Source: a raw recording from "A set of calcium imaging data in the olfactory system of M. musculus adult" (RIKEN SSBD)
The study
Two-photon GCaMP imaging in living adult mice of olfactory sensory neurons and of mitral/tufted cell dendrites in olfactory bulb glomeruli, under controlled nasal airflow. Series vary airflow rate, odor, dilution, and periodic versus continuous airflow.

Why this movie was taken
It is one trial of many, not selected for its content and possibly uneventful. A tracheotomized mouse receives butyric acid (1:100, from the file label) for 12 s, with artificial sniffing at one cycle per 0.6 s (inferred). The cells are mitral/tufted cells expressing GCaMP3 (brighter when calcium rises); dendrites in glomeruli is inferred. Onset is not recorded; about 55 s is inferred from sampled trials of the series, so the end would be about 67 s. Both panels show the same 489 x 24 µm strip. Top: fluorescence (gray). Bottom: dF/F against the 48-53 s mean: black no change, red +30%, yellow +80%, white +150% or more (clipped), blue -25%, cyan -50%. There are 255 frames, 0.110 s apart, each the mean of 3 scans, covering 48.0-75.9 s of an 81 s recording. There is no motion or bleaching correction, so movement or focus shifts can also change the signal. No structures are labelled.

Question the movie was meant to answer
Does fluorescence in this strip change around the odor exposure, and if so where, when, in which direction, and with any relation to the sniff cycle?

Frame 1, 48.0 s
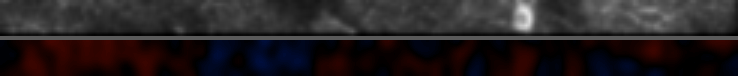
The mouse's mitral and tufted cells carry odor information out of the olfactory bulb. Each typically sends an apical dendrite into one glomerulus, where sensory axons expressing the same odorant receptor release glutamate onto the tuft. Depolarization and spiking admit calcium, which GCaMP3 reports as brighter fluorescence, while periglomerular and granule cells provide inhibition that can lower firing. Because tracheotomy separates breathing from nasal airflow, the pump sets each sniff, so the trial can test whether butyric acid drives these cells up or down, and whether calcium follows the 0.6 s cycle. GCaMP3 decays over several hundred milliseconds, so successive sniffs may partly fuse.

The tissue is now in its pre-odor state, about 7 s before the inferred onset. Diffuse, mottled fluorescence probably comes from dendritic neuropil, with patches that may be glomeruli but show no clear borders. One bright ring with a dark center looks like a cell body whose nucleus excludes GCaMP3, probably a tufted cell; its brightness could reflect high expression or high resting calcium. Deviations from baseline are weak and of both signs: the neuropil farthest from this cell is about 5% up, the stretch next to that neuropil about 3% down, and the cell itself slightly up. That fits resting fluctuation, sniff-coupled activity, noise or slight movement, which one frame cannot separate.

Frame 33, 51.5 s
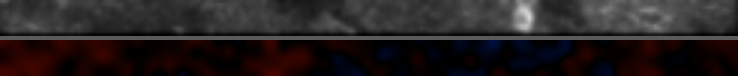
The mitral and tufted dendrites already fill with and clear calcium about once per pump cycle, before any odor is expected. Fluorescence along almost the whole strip crests together near 48.4, 49.0, 49.6, 50.2, 50.9 and 51.4 s, about 0.6 s apart, swinging by roughly 5-15% in the neuropil beyond the bright cell and less elsewhere. Clean-air sniffs probably drive this. In other mice, sensory axon terminals and tufted cells follow each sniff without added odor [PMC7378796], an effect attributed mainly to the sensory neurons' sensitivity to air pressure [PMC8007577]. The tissue does not shift sideways with the rhythm, although a pump-driven focus change could still contribute.

The bright, probably tufted cell adds a slower change of its own. It reaches about 15% above baseline at 48.4 s and 13% at 49.1 s, then declines to near or slightly below baseline from about 49.9 s. Its two early crests coincide with sniffs, so extra firing on those sniffs, followed by calcium clearance, would fit. The late dip need not mean inhibition, since the baseline average includes the earlier rise.

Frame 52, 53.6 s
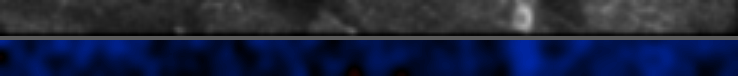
The tissue keeps following the pump before the inferred odor onset, dimming together between sniffs. Most of the strip falls near 51.7, 52.3, 53.0 and 53.6 s and recovers near 52.1, 52.6 and 53.2 s, so the shared dips repeat every 0.6 s rather than forming isolated events. The last two are the deepest: the neuropil reaches about 4-10% below baseline and the bright cell about 15% below at 53.6 s.

A pool of resting, sniff-driven firing that pauses between airflow pulses would lower calcium in many cells at once, and a swing this small within 0.2-0.3 s does not demand implausibly fast GCaMP3 decay. The swing is also uneven, weakest in the neighbor of the far-end neuropil and strongest beyond the bright cell, which fits glomeruli with different airflow sensitivity better than a uniform focus shift. Rhythmic axial movement remains possible, because outlines would barely change.

The bright cell's early rise now looks like a slow drift carrying the sniff ripple rather than one isolated burst.

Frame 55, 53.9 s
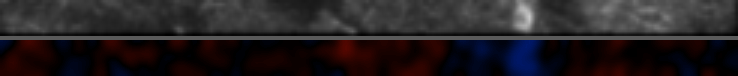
The tissue refills with calcium on the next sniff, still before the inferred odor onset, so this is not a butyric acid response. From its trough at 53.6 s the neuropil returns to near baseline by 53.7 s, crests roughly 1-7% above it at 53.8 s, and eases slightly by 53.9 s. The crest falls 0.6 s after the previous one, in step with the ripple seen since 48 s, so a small airflow-driven calcium rise is the simplest reading; focus movement locked to the pump could look similar.

The bright, probably tufted cell takes part but from a lower level. It climbs from about 15% below baseline to 4% below at 53.8 s, then sits about 9% below it again at 53.9 s, while the remaining neuropil is at or above baseline. Lower spontaneous firing could do this, although its baseline includes the earlier rise.

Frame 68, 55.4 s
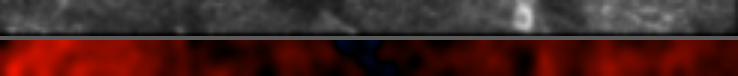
The first candidate odor response appears, probably as butyric acid reaches the epithelium and sensory axons drive the mitral and tufted dendrites. Calcium stays near baseline through 55.3 s; by 55.4 s the neuropil farthest from the bright cell jumps to about 20% above it. Neuropil beyond the bright cell rises roughly 8-13%, while the far end's neighbor and the central stretch rise only 2-7%. This uneven pattern fits differently tuned or differently timed glomeruli and exceeds the earlier ripple, but one frame cannot exclude focus or a single strong sniff; persistence is the test.

Beforehand, the tissue keeps its clean-air rhythm: it dims together near 54.2 and 54.8 s and recovers near 54.5 and 55.0 s, continuing the 0.6 s series without a missed cycle. The likely odor onset therefore comes at about the time the next sniff's rise was due.

The bright cell stays low through 54.8 s, 8-20% below baseline, then returns to baseline at 55.0 s. Since the neuropil recovered on each cycle, this outlasts the ripple, so lower firing or a local focus offset is possible.

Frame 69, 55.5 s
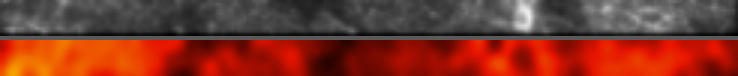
The odor response is now probably recruiting mitral and tufted dendrites strongly, as sensory axon input builds within the first sniff of butyric acid. In 0.11 s the neuropil farthest from the bright cell roughly doubles its gain, from about 20% to 40-50% above baseline. The neuropil beyond the bright cell climbs to about 20-35%, the far end's neighbor and the central stretch to about 20%, while the patch around the small central process reaches only about 8%. This far exceeds the earlier ripple of a few percent and keeps the far end in the lead, which strengthens the case for glomeruli driven unequally or at different latencies.

The bright, probably tufted cell joins late, going from near baseline to roughly 15-25%, less than the tissue along its flanks. It may be weakly driven, or its high resting fluorescence may shrink the fractional change. Its dark center is also less distinct, and nearly everything brightens together, so a small focus shift may contribute. Whether calcium holds through the next sniff remains the test.

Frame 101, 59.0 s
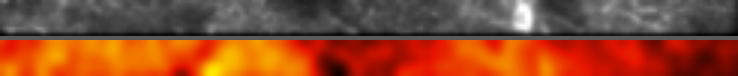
The odor response passes the persistence test, and calcium now climbs and falls with each sniff. Mitral and tufted dendrites reach a first plateau by 55.7-55.8 s, step up again from 55.9 s with the second sniff, and then ride swings of roughly 10-25% every 0.6 s. The far-end neuropil crests first on each cycle (56.1, 56.7, 57.4, 57.9 and 58.6 s), about 0.2 s before most of the strip (56.3, 56.9, 57.5, 58.1 and 58.8 s). Before odor these stretches crested together, so the odor itself has probably separated their timing, through receptor activation speed or local inhibition. Such a staggered order does not fit one shared focus shift.

Beneath the ripple, the far end peaks at 80-90% by 56.1 s and eases to about 50%. Its neighbor peaks near 93% at 56.9 s and is now the stronger, so the early spatial ranking does not hold. Neuropil beyond the bright cell peaks near 60-70% at 56.2 s and falls to about 20-40%; the central stretch goes from about 60% to 25-35%, and only the patch around its small process stays weak.

The bright cell climbs to about 65% and still holds 40-50%, so it is not weakly driven. Receptor adaptation and local inhibition probably shape these unequal declines.

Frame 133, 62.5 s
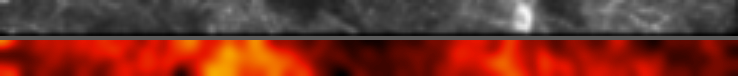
Calcium in the mitral and tufted dendrites drifts down while each sniff still refills it, so butyric acid is probably still being delivered (inferred end near 67 s) but driving less. The 0.6 s ripple continues, with the far end cresting about 0.2 s ahead of the rest. The fall in its cycle average takes seconds, far slower than GCaMP3 decay.

The decline is unequal. Averaged over a cycle, the far end slides from about 50% to 33% above baseline, while its neighbor goes from 63% to 45% and is clearly the strongest stretch. Neuropil beyond the bright cell falls from about 30% to 17%. The central stretch drops most abruptly: its crests fall from 33% at 60.0 s to 20% at 60.5 s, and by 62 s it rises only about 3-15% above baseline. The bright cell's body falls from about 50% to 25%, its flank from 60% to 40%.

A jolt shifts the tissue by under a micrometer at 59.2-59.4 s, and the sharp local flashes then are movement, not firing. Outlines otherwise hold, and the differing rates argue against focus drift or bleaching as the main cause. Receptor adaptation, presynaptic inhibition of sensory terminals and periglomerular inhibition could each contribute. The central fall shows lost excitation, not clear suppression.

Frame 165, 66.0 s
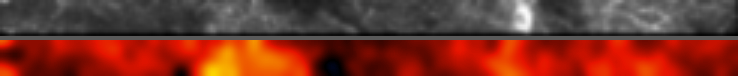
Mitral and tufted dendrites settle toward an uneven plateau on which every sniff is visible, probably because adapted sensory drive and local inhibition now roughly balance while butyric acid is still being delivered. The cycle average falls much more slowly than before: the strongest stretch goes from about 45% to 37% above baseline, the far end from 33% to 25%, and neuropil beyond the bright cell holds near 17-20%. Holding this level over many GCaMP3 decay times implies continuing input.

On top of it, neuropil beyond the bright cell swings by about 20% each cycle, cresting near 63.0, 63.6, 64.2, 64.8, 65.4 and 66.0 s. The strongest stretch and the central stretch crest with it, while the far end crests about 0.2 s earlier, at 62.7, 63.4, 64.0, 64.6, 65.2 and 65.8 s. So regular a rhythm at the pump period makes coupling to the sniff very likely, and the fixed lag suggests that different glomeruli are driven at different sniff phases.

The rise near the bright cell is strongest along its flank, with less in the body itself (roughly 20-25%). The central stretch stays weak, and one tiny spot repeatedly falls slightly below baseline from 63.7 s. Local inhibition is possible, but so is slight movement of the process beside it.

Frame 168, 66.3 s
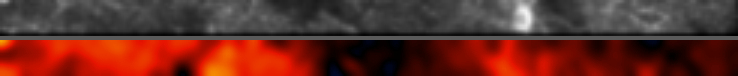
The mitral and tufted dendrites now show the staggered sniff ripple in close sampling, with calcium moving in different directions within half a cycle. Neuropil beyond the bright cell falls from about 25% to 8% above baseline in 0.33 s. The central stretch sinks from about 14% to near baseline, with faint spots just below it, and the strongest stretch eases from 40-50% to about 30-40%. The neuropil farthest from the cell instead dips to 10-20% at 66.1 s, then climbs to about 25-35%.

The fall is plausible for GCaMP3 decay between bursts of input, because resting firing can also drop between sniffs. The far end is simply already on its next rise: it has led the other stretches by about 0.2 s on each cycle of the plateau. In other olfactory bulb recordings, mitral and tufted cells peak at different sniff phases, which could explain this. Outlines hold and the stretches are offset by about a third of a cycle, neither together nor opposite, so rhythmic focus shift or tilt fits poorly.

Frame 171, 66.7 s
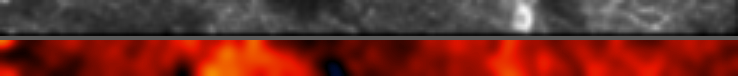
The mitral and tufted dendrites complete another full sniff cycle, with different stretches filling with calcium at different moments. Neuropil beyond the bright cell rebounds from about 8% to 27% above baseline by 66.6 s, then eases slightly. It was similarly high at 66.0 s, so its peaks again lie 0.6 s apart, the pump period. The strongest stretch crests at about 35-50% near 66.5 s, while the neuropil farthest from the bright cell falls from 25-35% to about 10-20%. The central stretch recovers to roughly 10-15%, although its tiny low spot persists.

This staggered order fits sniff-driven input reaching different dendrites at different phases, perhaps shaped by local inhibition. The full rebound shows that odor drive has not begun to fail. Outlines hold, and a constant lag of about 0.2 s is hard to get from one rocking movement, although the pump phase itself is not recorded. The bright cell's flank changes only slightly.

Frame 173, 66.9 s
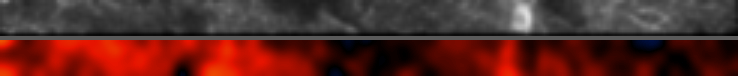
Mitral and tufted dendrites repeat the staggered pattern of the previous sniffs, as expected if each pump stroke drives them. Neuropil beyond the bright cell drops from about 22% to 5% above baseline in 0.22 s, the strongest stretch eases from about 30-40% to 20-30%, and the central stretch returns to near baseline. Meanwhile the neuropil farthest from the cell climbs from about 10-20% to 20-30%. The same divergence appeared near 66.3 s, 0.6 s earlier.

Sniff-timed excitation at different phases could explain this order. The fall beyond the cell is rapid, but a resting level maintained by ongoing firing leaves calcium room to fall toward and below it between bursts, so tissue tilt is not needed. This trough is slightly deeper than the last, with one small patch just below baseline; weakening drive or local inhibition is possible. The rise at the far end argues against a general loss of odor input. The bright cell's flank falls from about 35% to 24%, while tissue just beyond it falls toward baseline.

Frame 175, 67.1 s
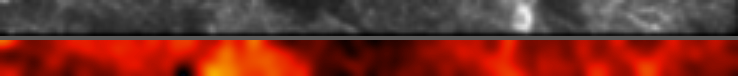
Mitral and tufted dendrites refill with calcium on another sniff, so odor-driven input probably still arrives near the inferred odor end (about 67 s). Neuropil beyond the bright cell climbs from about 5% to 25% above baseline in 0.22 s, mostly in the last 0.11 s, and the strongest stretch rises from about 20-30% to 35-45%. The central stretch recovers only to about 10%. Neuropil farthest from the cell instead crests near 67.0 s and starts to ease, keeping its lead and the 0.6 s spacing.

This repeat again fits drive by the pump, and the fixed stagger favors a neural cause over shared movement. The patch below baseline at 66.9 s is now clearly above it, so that deeper trough was neither sustained inhibition nor lasting loss of drive. It lies beside a faint ring, probably another cell body. The bright cell's flank rises with the rest, from about 24% to 32%.

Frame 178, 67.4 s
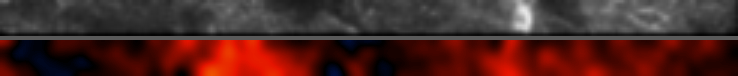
Mitral and tufted dendrites now lose calcium together, the first hint that butyric acid drive may be ending, close to the inferred 67 s offset. Neuropil farthest from the bright cell starts falling first, from about 20-30% above baseline to only 1-7% above it in 0.33 s, with patches slightly below. Neuropil beyond the cell holds through 67.2 s, then drops from about 27% to 11%, while the strongest stretch eases from about 35-45% to 20-30%. The cell's flank weakens from about 32% to 22%.

The staggered starts still fit sniff timing, but at this point of every recent cycle the far end was already climbing. Here it is still falling and lower than in those cycles, so a missing or weaker odor-driven input is plausible. Because this stretch leads on each sniff, it should be the first to show a change in the inhaled air. The next sniff must show whether it refills.

Central and far-end patches slightly below baseline could reflect local inhibition after excitation, but remain within earlier flicker.

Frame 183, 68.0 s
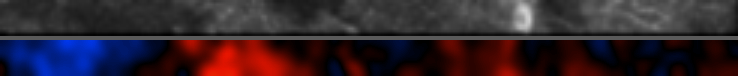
Butyric acid drive has probably ended, and the mitral and tufted dendrites farthest from the bright cell are going into an undershoot. In earlier cycles they would have refilled by about 67.6 s. Instead their calcium signal sinks steadily, from just above baseline to roughly 6-15% below it by 68.0 s, about 20% in the deepest patches. Clear resting activity must be falling for GCaMP3 to drop this far: adapted sensory axons responding less to clean-air sniffs, periglomerular or granule-cell inhibition outlasting excitation, or after-hyperpolarization could each do it.

The other stretches decline without this dip. The strongest stretch, directly next to the undershoot, eases only to about 15-20% above baseline. Tissue beyond the cell recovers weakly around 67.7-67.8 s, one sniff after its last refill, with a gain of only a few percent instead of about 20%, then returns to baseline, so a much smaller sniff ripple persists.

This local, progressive fall exceeds the earlier flicker, making a shared focus shift unlikely; local tilt remains possible. The low far-end patches at 67.4 s were probably its start.

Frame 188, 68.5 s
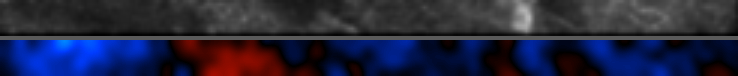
Excitation is fading across the strip, and most mitral and tufted dendrites now fall below resting calcium, so the undershoot is no longer confined to the far end. That end deepens to about 12-20% below baseline, 25% in its lowest patches, while its strongest neighbor eases to roughly 5-15% above. Central neuropil slides about 8% below.

Tissue beyond the bright cell drops at 68.1 s to about 7% below baseline and gains only 2-3% near 68.4 s, when the next sniff peak was due. The sniff ripple is therefore much reduced, probably because odor-driven input has stopped and adapted sensory axons or lingering inhibition hold firing down. If the pump also stopped, that would fit too, though the faint crest suggests that it still runs.

The bright cell's body falls about 10% at the same moment, from just above baseline to about 7-11% below, while its flank stays slightly raised. The drop comes when the falling phase of a sniff was due, and the tissue does not jump sideways, so it needs no movement to explain it.

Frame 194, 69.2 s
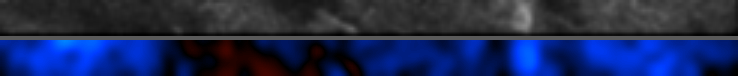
The mitral and tufted dendrites keep sinking below resting calcium, now by slow decay with hardly any sniff ripple. The strongest stretch, the last one still excited, falls from about 5-15% above baseline to near zero. Most tissue beyond the bright cell slides from about 9% to 20% below, and central neuropil reaches about 10% below. The far end, which led the undershoot, has leveled off near 15-22% below.

The central stretch and the strongest stretch show only a faint crest near 69.0 s, a gain of a few percent or less, so sniff-driven input is weak. Adapted sensory axons, lingering inhibition or a stopped pump could each explain this; adapted axons or a stopped pump would also remove the clean-air drive that the pre-odor ripple revealed in the baseline.

The bright cell's body deepens gradually from about 11% to 28% below baseline, and its flank loses its rise. So gradual a fall favors falling calcium, although its ring dims in place, so slow focus drift could contribute.

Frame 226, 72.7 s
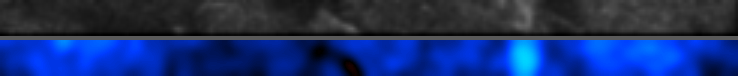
The mitral and tufted dendrites settle at a calcium level below their pre-odor rest. The strongest stretch, the last still excited, crosses baseline by about 69.4 s and levels near 10% below. Central neuropil reaches roughly 15% below, most tissue beyond the bright cell 25-28%, and the far end 20-25%. Most of the change is over by 71.0 s, well after GCaMP3 decay from the odor response should have finished.

The depth of this deficit follows the earlier clean-air ripple, not the odor response: stretches that rippled most before odor fall furthest, while the strongest odor responder, which barely rippled, falls little. The sniff ripple itself shrinks to about 1% or less. Firing driven by clean-air sniffs has therefore probably been lost. Sensory adaptation could do this; in other mice it reduces glomerular responses for minutes after a 30 s odor [PMC4585128]. Lasting inhibition or a stopped pump remain alternatives.

The bright cell deepens to more than 40% below baseline by 71.0 s and holds there. High resting activity could leave room for that. Its ring fades, but the small central process and nearby texture stay equally sharp, and the process stays near baseline, so general defocus or bleaching is not the main cause; a local focus change at the cell remains possible.

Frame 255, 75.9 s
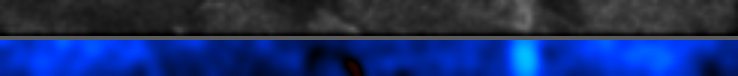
The mitral and tufted dendrites hold their low calcium state to the end, almost 9 s after the inferred odor offset. The far end stays about 20-23% below baseline, its once strongest neighbor about 11% below, and most tissue beyond the bright cell about 26% below. The neuropil between the central process and the bright cell eases from about 17% to 13% below, and the bright cell from 43% to 41%, hints of recovery no larger than flicker.

A faint rhythm near 0.6 s survives, but averages only about 1% in amplitude or less, against roughly 4% before odor. The pump therefore probably still runs while the cells respond much less to each clean-air sniff, which favors adapted sensory axons or lasting inhibition over simply losing the airflow; a weaker pump stroke could look the same. GCaMP3 decay cannot explain so long a deficit, and a small central process that stays near baseline argues against general bleaching or defocus.

Overall, the tissue shows a sniff ripple before odor, a clear, regionally uneven rise near odor onset with larger and staggered sniff ripple throughout, then a sustained undershoot in which that ripple nearly disappears.

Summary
Mitral and tufted dendrites receive glutamate from sensory axons in glomeruli, fill with calcium as they depolarize, and are restrained by local inhibition. Before odor they already pulsed together every 0.6 s, by a few percent, probably because the sensory neurons respond to each clean-air sniff.

Calcium rose within the first odor sniff, from 55.4 s. The neuropil farthest from the bright, probably tufted cell led and reached 80-90% above baseline by 56.1 s; its neighbor peaked near 93% at 56.9 s; the central stretch reached about 60% and lost most of it by 61 s. Drive then declined unequally over seconds, probably by adaptation or inhibition. Every sniff remained visible, and the far end now crested about 0.2 s before the rest.

From 67.4 s the far end failed to refill and fell below baseline by 67.7 s; nearly all other tissue followed by 69.4 s. The low state lasted to 75.9 s, with the sniff ripple almost gone.

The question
Yes. Fluorescence rises across nearly the whole strip at 55.4 s, most strongly at the far end and its neighbor, stays raised for about 12 s while declining, and falls from 67.4 s to a sustained deficit of about 10-28% in neuropil and just over 40% in the bright cell.

Relation to the sniff cycle is clear in period: a 0.60-0.61 s ripple runs through the pre-odor time (about 4% amplitude) and the odor (up to about 10%), then shrinks to 1% or less. Pump phase was not recorded, so locking to the stroke itself is inferred. Sideways movement at this period is negligible and only one brief jolt, at 59.2-59.4 s, is evident, but axial movement is not measured. Odor times are inferred, and one trial without a clean-air control cannot establish that butyric acid was the cause.

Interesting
1. The deficit after odor matches where the clean-air ripple had been largest, not where the odor response was largest. Odor may leave sensory axons adapted, removing sniff-driven resting activity; in other mice, suppressed mitral/tufted calcium nearly always came with suppressed glutamate input [PMC8059884]. Fairly confident of the match, less of the cause, since lasting inhibition, a weaker pump stroke or uneven background could contribute. Imaging sensory terminals or glutamate with the pump logged, and blocking GABA receptors, would separate these.

2. The stretches crested together before odor, but with odor the far end led by about 0.2 s, a third of a cycle, on every sniff. Odor may shift the phase of airflow-driven activity differently in each glomerulus. Confident of the lag, moderately of its neural origin. Other odors, dilutions and a calcium-insensitive reference fluorophore would test it.

3. The far end peaked early and declined, whereas its neighbor peaked later and stayed higher. Receptor affinity, adaptation or inhibition may differ. Fairly confident of the time courses, but not that they are separate glomeruli. Repeated trials across dilutions, with glomeruli mapped and sensory input imaged, would show whether the difference is inherited or arises in the bulb.

